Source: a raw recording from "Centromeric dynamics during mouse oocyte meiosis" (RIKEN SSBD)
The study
Confocal time-lapses of mouse oocytes in meiosis, covering SUMO, PIAS ligases (enzymes that attach SUMO to proteins), Sgo2 and PP2A at centromeres, and centromeric cohesion.

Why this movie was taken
It is one of several recordings of oocytes expressing mNeonGreen-PIAS1-CENP-C. CENP-C is a centromere protein, so the fusion is presumably meant to bring PIAS1 to centromeres; oocytes expressing mNeonGreen-CENP-C without PIAS1 were also filmed, probably as the control. Green is the fusion; magenta is H2B-mCherry (chromosomes). Single panel, no transmitted light. Each frame is a maximum projection of 10 planes 2.7 µm apart, so depth is lost and objects at different heights can overlap. 43 frames, about 20.1 min apart, 0 to 842.4 min; time zero is the start of the file, and the meiotic stage there is not recorded. Field 30 µm, 0.068 µm per pixel. 13 frames are missing and black. Whole-field jumps are probably re-centring. Images are smoothed, gamma 0.8, fixed contrast per channel; bleaching is uncorrected, so fading is not by itself loss of protein.

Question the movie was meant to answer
When PIAS1 is fused to CENP-C, where is the fusion over time, and how do the chromosomes behave during meiosis?

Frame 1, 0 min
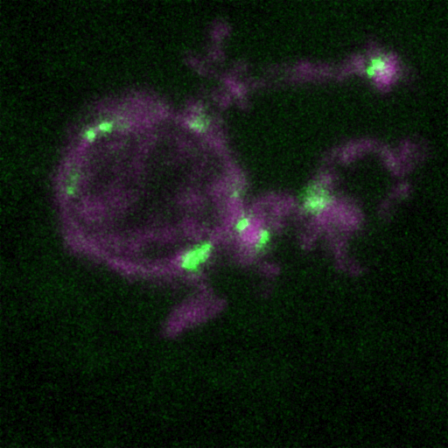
This is the nucleus of a mouse oocyte, in which 20 pairs of homologous chromosomes, each pair joined by crossovers as a bivalent, wait in prophase I. Mouse centromeres lie almost at the chromosome ends, embedded in heterochromatin that gathers into chromocentres. On resumption of meiosis, the envelope normally breaks down, chromosomes condense, and a spindle captures their kinetochores. Separase then cleaves arm cohesin so that homologues part, while Sgo2 and PP2A protect centromeric cohesin and hold sister chromatids together until meiosis II (PMC5612927). Tethering PIAS1 to CENP-C probably tests whether excess SUMO ligase at centromeres disturbs that protection or chromosome segregation.

The oocyte is still at the germinal vesicle stage. H2B-mCherry shows decondensed chromatin wrapped around a dark sphere about 10 µm wide, surely the nucleolus, with loose strands reaching into the nucleoplasm and no separate bivalents. That perinucleolar shell resembles the surrounded-nucleolus state, which in other work marks largely transcriptionally silent, developmentally competent oocytes (PMC10380668). The fusion already sits in roughly ten foci or patches, on the nucleolar rim and on denser chromatin knots away from it. Forty homologous centromeres should be present, so the larger patches probably each hold several clustered in a chromocentre, although projection may merge some. The hazier patches may be out of focus or fusion spread over pericentromeric chromatin.

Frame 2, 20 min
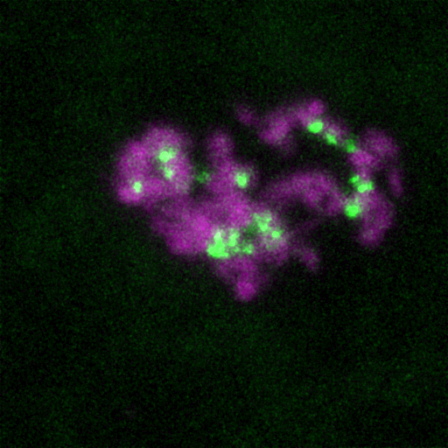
The oocyte has resumed meiosis and is condensing its chromosomes. The roughly 10 µm nucleolus no longer shows as a dark sphere, and the chromatin that wrapped it has drawn into thick, brighter H2B-mCherry arms and clumps spanning about 19 µm instead of roughly 25. Brighter signal probably means the same histones packed more tightly, although a focus shift could add to it. Rising CDK1 activity normally drives this, through condensin loading and nucleolar disassembly. The envelope has probably broken down or is about to, but it is unlabelled. Individual bivalents are not yet clear.

The fusion stays on chromatin, now in more numerous, smaller foci. A lumpy group occupies the central mass, and others are strung along the outlying arms. Chromocentres are probably loosening as condensation pulls their chromosomes apart, though the change in nuclear shape prevents matching each patch to its descendants. PIAS1-CENP-C therefore remains focal during condensation, as expected for centromeres.

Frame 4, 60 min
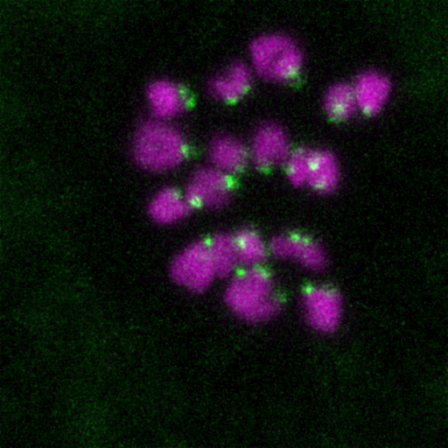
The oocyte has completed condensation and entered prometaphase I: the tangled mass has resolved into about 16 to 18 compact, rounded bodies, mostly 2.5 to 3.5 µm across. These are surely bivalents, with overlap or limited depth hiding the rest of the expected 20. Condensin probably drove the shortening, and such scattered bivalents imply that the envelope has broken down, though it is unlabelled.

PIAS1-CENP-C now marks small foci at the edges of individual bivalents, often two side by side, as expected for homologous centromeres. The foci mostly face inward and the arms outward. In other mouse oocytes, a growing microtubule ball produces this arrangement by pushing arms outward while kinetochores engage it, but it could also be inherited from centromeres gathered around the nucleolus. No bivalent is clearly stretched between opposed foci, so stable biorientation is unlikely. The large, saturated patches have gone, yet the brightest single foci are no weaker, so clusters have probably split into individual centromeres rather than lost fusion.

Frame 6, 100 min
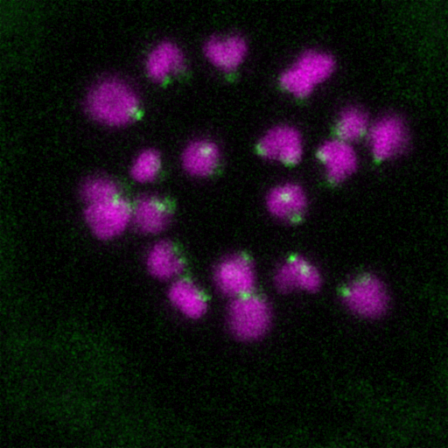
The oocyte remains in prometaphase I, and its bivalents have moved apart into a looser, roughly ring-like array. The array has widened from about 17 to 22 µm in one direction while staying about 20 µm in the other, leaving much of the middle free of chromatin. About 19 bodies can be counted, close to the expected 20, so the extra bodies probably come from less overlap rather than from homologues separating.

Most PIAS1-CENP-C foci still face the interior, with the arms outward. That this polarity persists as the array expands favours a microtubule ball pushing arms outward over simple inheritance from the nucleolus, although no spindle is labelled. The few inner bivalents, some with a focus over their chromatin, may lie above or below that ball.

Several bivalents show paired foci about 1.5 to 2 µm apart, probably homologous centromeres, but none is stretched between opposite poles and no plate has formed. The fusion stays centromeric; its foci have dimmed by about a quarter, which could be bleaching, focus or loss of fusion.

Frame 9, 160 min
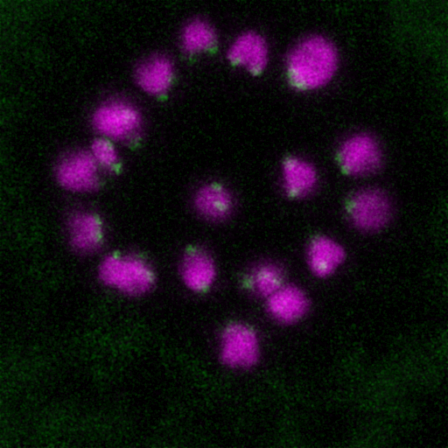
The oocyte is still in prometaphase I, and its bivalents have been cleared further toward the periphery. The array is rounder, about 23 µm across in both directions instead of roughly 22 by 21, and fewer bivalents remain inside it. About 18 bodies are countable, one probably an overlapping pair, so homologues show no sign of separating.

Chromosomes covering a whole microtubule ball should also project across the middle. This emptier centre therefore hints at a prometaphase belt, the equatorial ring that bivalents form in other mouse oocytes, seen roughly along the future spindle axis. The unlabelled spindle and limited depth leave this uncertain.

PIAS1-CENP-C stays in centromeric foci, most still facing inward. One inner bivalent now carries foci at opposite ends, about 2.8 µm apart, which could mean its homologous kinetochores are being pulled apart, but rotation could also expose this spacing. No plate has formed. Foci are fainter, with bleaching or focus still possible.

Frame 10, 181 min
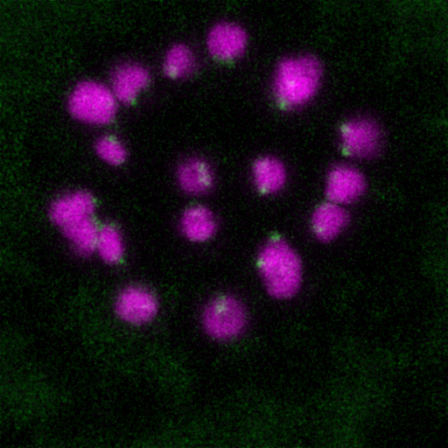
The oocyte stays in prometaphase I, and its bivalents shift positions without yet congressing. The outward clearing has stalled: the array is still about 21 to 23 µm across, and three bivalents now clearly lie inside it, one probably having moved in from the lower rim. This weakens the hint of an empty-centred prometaphase belt, although a tilted belt or ball would also project some bivalents there. Dynamic, unstable kinetochore attachments probably allow this shuffling; in normal mouse oocytes, they take hours to stabilise.

The bivalent with foci 2.8 µm apart probably became that third inner one, and it no longer shows opposed foci, so stable biorientation is unsupported. One body is now 4 µm long, but both visible foci lie toward its inner end and side, suggesting two overlapping bivalents rather than one stretched. About 18 bodies give no sign of homologue separation. PIAS1-CENP-C still marks faint, mostly inward-facing centromeres.

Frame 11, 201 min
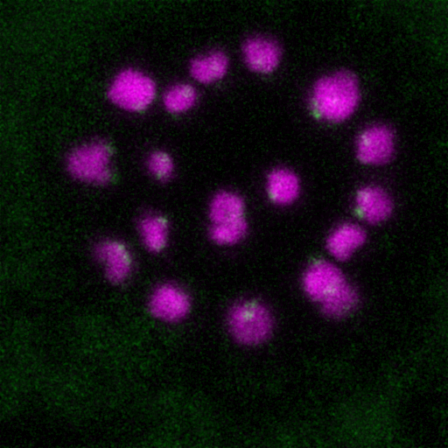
The oocyte is still in prometaphase I, with bivalents moving past one another but not gathering into a plate. The array stays about 22 by 21 µm, and its three inner bivalents remain inside, so 20 more minutes have brought no congression, only rearrangement. Two of the inner bivalents have drawn together from about 3.3 to 1.6 µm, centre to centre, and now touch or overlap in projection. A touching pair on the left rim has probably come apart; both likely descendants carry paired PIAS1-CENP-C foci, which marks them as whole bivalents rather than parting homologues.

The 4 µm body now shows as two offset, overlapping bodies, supporting the earlier reading of two bivalents. About 19 bodies are countable, consistent with intact bivalents. Kinetochores are probably still making transient, mainly lateral microtubule contacts, though the spindle is unlabelled. PIAS1-CENP-C remains at faint centromeric foci, mostly facing inward, with no sustained opposed stretching to suggest biorientation.

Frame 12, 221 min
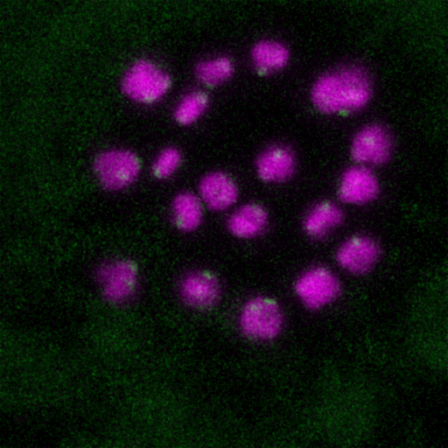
The oocyte remains in prometaphase I, but several bivalents have moved inward, a possible first step toward congression. Two former rim bivalents have probably shifted about 2 to 2.5 µm toward the interior, leaving roughly five inside, and the array has narrowed from about 22 to 20 µm along its wider direction. No plate has formed, and one 20-minute step could still be shuffling or a change in tilt.

The touching inner pair has separated to about 2.8 µm, and the offset rim pair has probably come apart too, confirming distinct bivalents. Nineteen bodies are visible; one, broadened to about 4 µm, may be two overlapping, giving the expected 20 with no sign of homologues parting.

PIAS1-CENP-C foci on rim bivalents still mostly face inward. Three elongated bivalents, however, show faint foci near opposite ends, about 2 µm apart, along similar axes. This may be early biorientation along a forming spindle axis, but rotation could mimic it.

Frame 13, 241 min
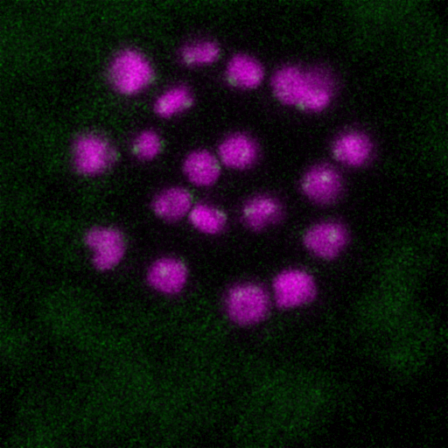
The oocyte is still in prometaphase I, and a little more of its chromatin has moved inward. After subtracting a whole-field shift of about 1.8 µm, one right-flank bivalent has moved roughly 2.3 µm inward and joined the inner group, now five close together with two others just inside the left rim. The outer array stays about 20 µm across with no plate, so this is slow and piecemeal, whether early congression or continued shuffling.

Two slim bivalents near the left rim keep PIAS1-CENP-C foci at opposite ends, about 1.6 to 1.8 µm apart. Their axes, and that of the newly inward bivalent, seem to have turned the same way, more than the array itself rotated. That modestly favours an unstable shared spindle axis over chance orientation, but the spacing has not widened, so strong tension is unproven. Many rim foci still face inward.

The broad body now shows two lobes, strengthening the count of 20 intact bivalents.

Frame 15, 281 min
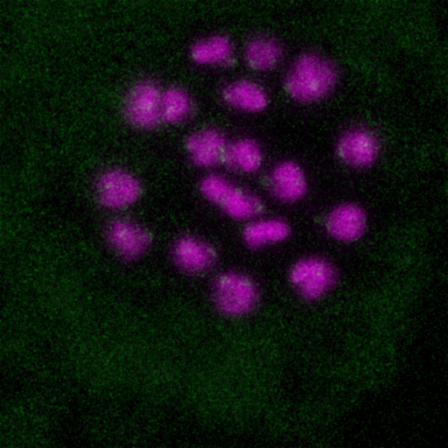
The oocyte is still in prometaphase I: its bivalents keep rearranging and a few more may have moved inward, but they have not aligned. The centre now holds five bodies, one probably two bivalents, while most of the others still ring them. The array is about 19 µm across, so any congression remains slow. With 40 minutes between views, most bivalents cannot be followed individually.

The inner body about 5 µm long is probably the formerly touching pair, now overlapping end to end along the same axis, rather than one stretched bivalent. Below it, a slim two-lobed body about 3 µm long could be an elongated bivalent, but no clear PIAS1-CENP-C foci mark opposite ends. The earlier opposed-foci pairs are no longer clear either, which weakens the case for early biorientation.

Several rim centromeres still face inward, some just beyond the chromatin edge, perhaps pulled by microtubules. The 18 to 20 likely bivalents give no sign of homologues separating.

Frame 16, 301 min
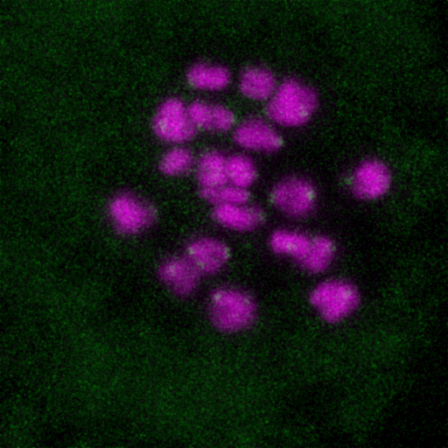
The oocyte remains in prometaphase I, but its bivalents have started to gather more convincingly: the first stage of congression is probably under way. After allowing for a whole-field shift of roughly 1.6 µm, bivalents on both flanks of the upper half moved about 1.5 µm inward, narrowing that part from about 14 to 11 µm. The full array still spans 18 to 19 µm, with outlying bivalents and no plate.

About six elongated bivalents, several stacked side by side, now lie along roughly the same axis. Two bodies, including a rounder inner one, show PIAS1-CENP-C foci at opposite ends, about 2.5 µm apart. This revives the case for biorientation along a forming spindle axis, although the spindle is unlabelled and lasting tension remains unproven. One outlying bivalent still has an inward-facing focus just beyond its chromatin, probably a kinetochore under pull.

The 5 µm inner body has probably resolved into two slim bivalents lying side by side. Twenty bodies are now countable, strongly suggesting that homologues remain paired.

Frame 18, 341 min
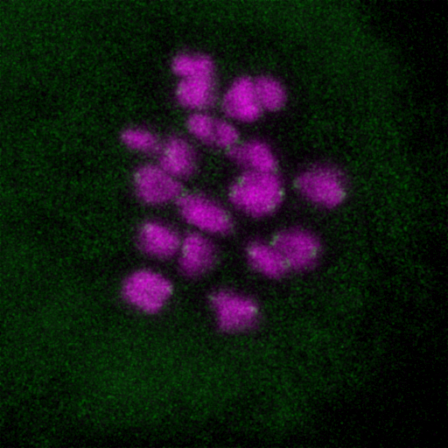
The oocyte is probably bi-orienting many of its bivalents: microtubules from opposite poles appear to be pulling homologous centromeres apart while chiasmata and arm cohesin resist. At least five bivalents now carry PIAS1-CENP-C foci at opposite ends, about 2.4 to 3.2 µm apart, on nearly parallel axes. So many aligned pairs make chance rotation unlikely, giving the strongest evidence so far for a shared spindle axis, although the spindle is unlabelled.

Congression has also advanced. The array has narrowed from about 19 to 15 µm roughly along that axis but still spans about 19 µm across it, as expected if bivalents on both sides are moving toward the spindle equator. They remain staggered around a central gap, so this is late prometaphase I at most, not a metaphase plate.

One broad inner body carries four foci, two on each side, and is probably two overlapping bivalents. Counting it as two gives about 19 to 20, with no sign of homologues separating. The fusion therefore remains centromeric and has not prevented apparent bi-orientation.

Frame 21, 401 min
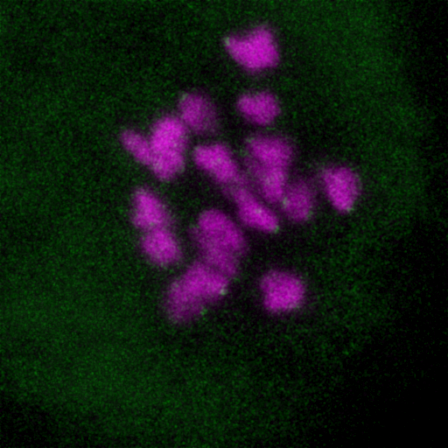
The oocyte has not turned its apparent bi-orientation into a metaphase plate, and congression has stalled. The array still spans about 16 to 17 µm along the bivalents' prevailing axis, against 15 to 16 µm before, it has spread from about 18 to 20 µm across that axis, and several bivalents lie far from any equator. Many long axes have turned by roughly 20°, so a spindle may be rotating or reorganising. Somewhat fewer PIAS1-CENP-C foci stand out, and only one or two bivalents show plausible opposed pairs. Some of the opposed attachments inferred at 341 minutes may therefore have been lost, although bleaching, rotation or overlap could hide foci.

A chain nearly 8 µm long crosses the middle, joined by faint H2B-mCherry. It is probably two bivalents end to end, since about 19 bodies remain and none shows clear homologue separation.

Congression in meiosis I takes about four hours in other mouse oocytes (PMC6680117), so roughly six hours after condensation began a plate would be expected. The fusion may disturb kinetochore attachment, but imaging stress or overexpression could also slow congression.

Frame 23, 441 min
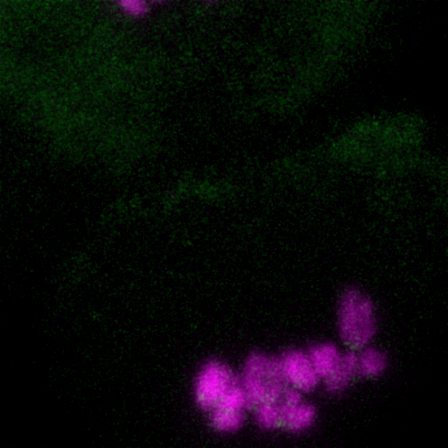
The oocyte has most likely passed through anaphase I and is pinching off its first polar body: separase has probably cut arm cohesin, letting homologues part toward opposite spindle poles. The set in full view, a compact row about 13 µm long, lies in a compartment with little PIAS1-CENP-C haze, across a dark cleft from brighter cytoplasm, so it is probably the polar body's. A fragment of the other set shows at the field edge, over 20 µm away, inside that brighter cytoplasm. The row has only about ten bodies and roughly half the earlier chromatin area, as expected for separated dyads. An unequal split of intact bivalents remains possible, since the second set is cut off and the separation itself was missed.

One body about 4 µm long lags on the side toward the oocyte. Its faint PIAS1-CENP-C focus faces the row, suggesting its centromere leads poleward and its arms trail. A handful of other foci persist on the row, so some fusion is still centromeric, but they are too few and weak to judge sister centromere cohesion.

Homologues parted within 40 minutes of a staggered array, so if a metaphase plate formed, it was brief. Division about seven hours after condensation began is not late, and the tethered ligase evidently did not block it.

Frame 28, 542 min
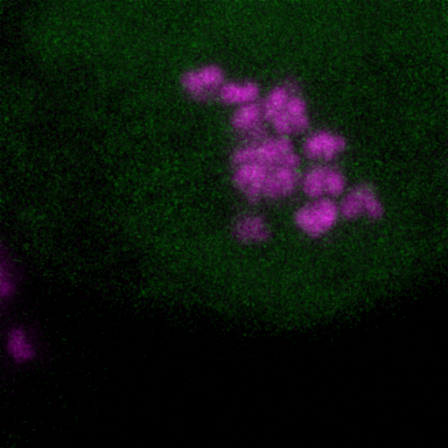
The oocyte has probably completed meiosis I, and the chromosome set it kept, now in view, has most likely entered prometaphase II. For the first 40 minutes the row that probably belongs to the polar body curled and then loosened, and its lagging body no longer stood clearly apart. After an unseen hour and a probable re-centring, a different set fills the view: about 12 to 14 bodies spread over some 13 by 11 µm without a tight plate. It lies in cytoplasm with bright PIAS1-CENP-C haze, whereas the row lay in a compartment with almost none, so the two are not the same chromosomes. In other mouse oocytes prometaphase II begins roughly 80 minutes after anaphase I starts (PMC6680117), which fits this timing.

Several bodies have two lobes about 1.2 µm apart, as expected for dyads whose sister chromatids are still joined. That suggests Sgo2-PP2A protected centromeric cohesion despite the tethered ligase. Intact bivalents could look similar, however, and PIAS1-CENP-C foci are too faint to locate the centromeres; its diffuse signal mainly outlines cytoplasm.

A few H2B-mCherry bodies lie almost 20 µm away, outside the oocyte's edge, and are probably the polar-body set.

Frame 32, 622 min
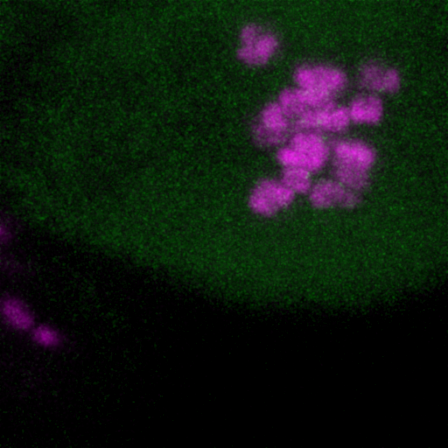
The oocyte remains most likely in prometaphase II, with its chromosomes jostling on an incomplete or unstable spindle. The set drew into an uneven band, spread again, and briefly stacked about 4 µm-long bodies side by side at 602 minutes. That parallel stacking might be dyads pulled along a shared axis or overlapping end to end, but it was not sustained, and no plate followed. One body has stayed apart from the main cluster since 562 minutes, probably a chromosome yet to congress.

About 13 bodies are distinguishable, several still two-lobed, so nothing suggests widespread sister separation; overlap could hide the rest of the expected 20 dyads. PIAS1-CENP-C specks barely exceed the haze, leaving centromeric cohesion untested directly.

The cytoplasmic edge curves with a radius of roughly 30 µm, favouring this as the oocyte's own set. The other, probably in the first polar body, showed several separate, condensed bodies before mostly leaving view, suggesting no nucleus re-formed.

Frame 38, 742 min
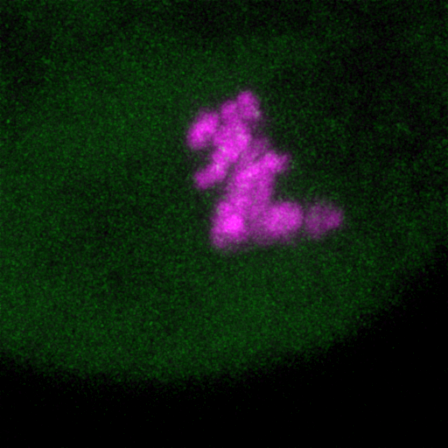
The oocyte's chromosomes are probably congressing toward a metaphase II plate, though alignment is still incomplete. After loosening again around 682 minutes, they have drawn into a band about 10 µm long and mostly 4 to 5 µm wide. Elongated bodies stacked across it at 642 and again at 722 minutes, so the parallel order I called unsustained does recur, as expected if dyads repeatedly gain and lose opposed pulling on a bipolar spindle. The isolated body can no longer be singled out, but two bodies now project about 6 µm from one end, so some dyads remain poorly aligned or the plate is bent.

At 722 minutes rods lay in two columns, but they compacted afterwards, which argues against anaphase II. A few PIAS1-CENP-C specks on the chromatin now rise above the haze, so some fusion is probably still centromeric, but overlap and their weakness still prevent judging sister cohesion. The set stays some 6 to 9 µm from the cell edge, fitting a spindle held near the cortex. The other set briefly reappeared as condensed clumps beside faint cytoplasm, supporting a polar body without a re-formed nucleus.

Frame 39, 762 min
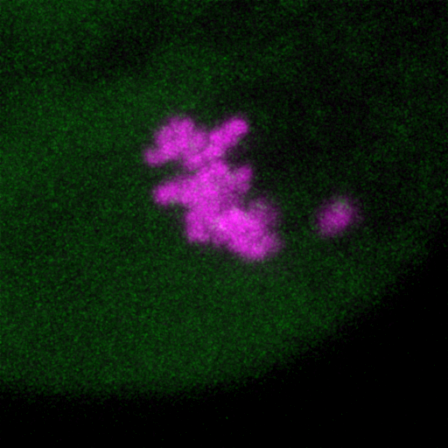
The oocyte is still trying to build its metaphase II plate, but one chromosome has been left out. The outermost of the two bodies that projected from the band now stands alone across a gap of nearly 3 µm. The main set has hardly moved relative to the cell edge; the outlier itself has moved some 3 to 4 µm outward, while the inner projecting body has probably rejoined the set. This favours a chromosome travelling away from the equator over the bent plate I allowed at 742 minutes.

At about 2.5 µm across, the outlier is probably a whole dyad rather than a lone chromatid. Its kinetochores may be attached to one pole or not stably attached; in other mouse oocytes dyads move poleward early in prometaphase II, probably through attachments of both sisters to one pole (PMC6680117). A faint PIAS1-CENP-C focus lies on its outer side, compatible with a poleward pull, but it is too weak to prove orientation.

The main set spans about 11 µm, with rods still projecting roughly crosswise. That supports dyads pulled along a shared, unlabelled spindle axis, but the ragged 5 to 7 µm width shows incomplete congression. No two comparable groups have formed, so anaphase II is not evident, and overlap still hides sister cohesion.

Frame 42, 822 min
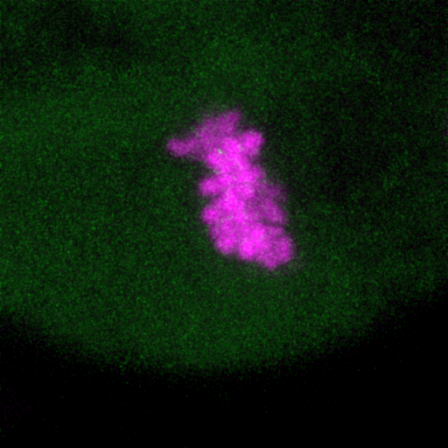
The oocyte is now close to a metaphase II plate, having drawn most of its chromosomes into the most orderly band since meiosis I, but one chromosome has probably been left far behind. The band already had a fairly even long axis at 802 minutes. It is still about 11 µm long, and its main body has narrowed from a ragged 5 to 7 µm to about 5 µm. Short rods lie crosswise, as expected for dyads held between two poles. One slim rod has projected sideways from the upper end for at least 20 minutes, so alignment is incomplete.

The outlier is no longer in view and probably has not congressed. A body with a PIAS1-CENP-C focus was cut off by the field edge at 802 minutes, about 16 µm from the band against 8 to 9 µm at 762. It lay within the oocyte's bright cytoplasm, on the same side as the outlier and opposite the polar-body chromosomes last seen, so it was most likely the outlier moving farther off. In other mouse oocytes a few dyads travel up to 15 µm, about as far as a spindle pole, before returning (PMC6680117).

The plate stands nearly perpendicular to the nearest visible cell edge, implying an unlabelled spindle roughly parallel to the cortex, as is typical of mouse metaphase II. A few weak PIAS1-CENP-C specks on the band cannot test sister cohesion, but no two separating groups suggest anaphase II.

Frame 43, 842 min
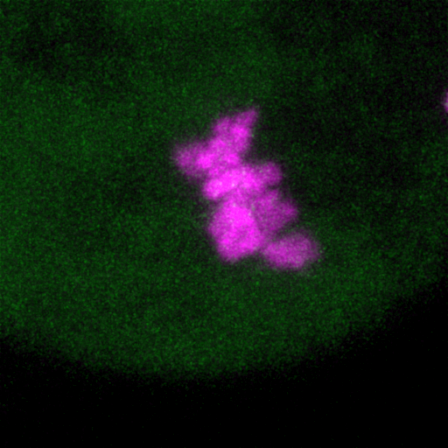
The oocyte has not held its near-plate: the metaphase II band has become ragged again, so congression is still reversible as the recording ends. The set remains about 11 µm long but now breaks into clumps 4 to 6 µm wide. A body about 3.5 µm long, probably a dyad or two overlapping, has swung roughly 1.5 µm outward at the lower end, joined only narrowly to the rest. Unstable kinetochore attachments probably explain this, although tilt could expose gaps. The 822-minute order was therefore brief. Prometaphase II congression takes about 70 minutes in other mouse oocytes (PMC6680117), so 300 minutes after this set was first seen, alignment is much delayed.

A roughly 5 µm crosswise row may be aligned dyads end to end. Without two matching groups, anaphase II is not evident. Chromatin re-entering at the field edge, within the oocyte's cytoplasm, is probably the outlying chromosome, still unaligned.

PIAS1-CENP-C was brightly centromeric only in early meiosis I; weak specks still dot the band, mostly near its middle, where sister centromeres should lie, but they cannot test cohesion. The fusion permitted division I, and this oocyte alone cannot show whether it caused the poor alignment.

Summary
A mouse oocyte divides twice: it first parts homologues, then sister chromatids, which centromeric cohesin must hold together in between. At 0 min this oocyte was in prophase I, with chromatin wrapped around its nucleolus. By 20 min it was condensing, and by 60 min it carried compact bivalents. Over 100–201 min these lay in a ring around a mostly open interior, centromeres largely facing inward, probably around an unlabelled microtubule mass. Bivalents moved inward from about 221 min. Several showed apparent opposed pulling at 341 min, but no plate was seen by 401 min. At 441 min two distant chromosome groups lay on either side of a cleft: homologues had most likely parted, and the fully visible set, with one lagging body, was probably the polar body's. From 542 min the set kept by the oocyte behaved as in prometaphase II, with condensed, often two-lobed dyads. These gathered, scattered and regathered, came close to a plate at 822 min, and were ragged again at 842 min. One chromosome left the set at 762 min and was probably still far away at the end. Anaphase II was not evident.

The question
Largely for location, only partly for effect. The fusion occupied centromere-like foci on chromatin at 0 and 20 min, then the edges of bivalents from 60 min, and opposed foci at 301 and 341 min support centromeric placement. The foci then faded: the brightest at 401 min had about a quarter of their 60-min contrast. A few remained on the anaphase set at 441 min, and weak specks lay on the meiosis II chromatin, clearer at 742–842 min than at 542 min, so some fusion probably stayed at centromeres. Congression was slow, but homologues parted, so tethering did not block division I. Two-lobed dyads at 542 min argue against widespread early sister separation, but overlap and weak centromere signal prevent a firm test. Among the oocytes expressing CENP-C without PIAS1, one divided and by 722–842 min held a meiosis II plate with clear foci, while two formed meiosis I plates but had not divided by about 870 min. Controls thus vary, and SUMO, Sgo2 and PP2A were not imaged, so no effect can yet be assigned to PIAS1.

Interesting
1. PIAS1-CENP-C may leave centromeres as meiosis proceeds. Its foci fell to about a quarter by 401 min while cytoplasmic haze rose, and faded similarly in two other PIAS1-CENP-C oocytes. CENP-C alone kept about half its contrast at 461 min in one recording and most of it throughout in two others. In human cells, excess SUMO chains displace CENP-C and its partners from centromeres (PMC10172491), so the tethered ligase could evict its own anchor. Confidence is moderate: exposure may differ, early foci are saturated, and two of the controls stayed in meiosis I. Photobleaching recovery, ligase-dead PIAS1 and immunostaining for endogenous CENP-C would test it.

2. The haze inside the bivalent ring at 181 min was less than half that just outside it, and stayed lower through 401 min. A microtubule mass may exclude cytoplasmic material, which would support the inferred spindle ball, although residual nuclear space or focus could explain it. Confidence is low to moderate. Labelled microtubules, organelles and an inert fluorescent protein would test it.

3. Division I probably began without a stable plate, and meiosis II alignment was incomplete 300 min after the set was first seen, against about 70 min of congression reported elsewhere (PMC6680117). Unstable attachments and a permissive spindle checkpoint could link the two. Confidence is low: this is one oocyte, and a brief plate could fall between frames. Faster imaging with Mad2 and microtubule markers, compared with more CENP-C controls and ligase-dead PIAS1, would test it.

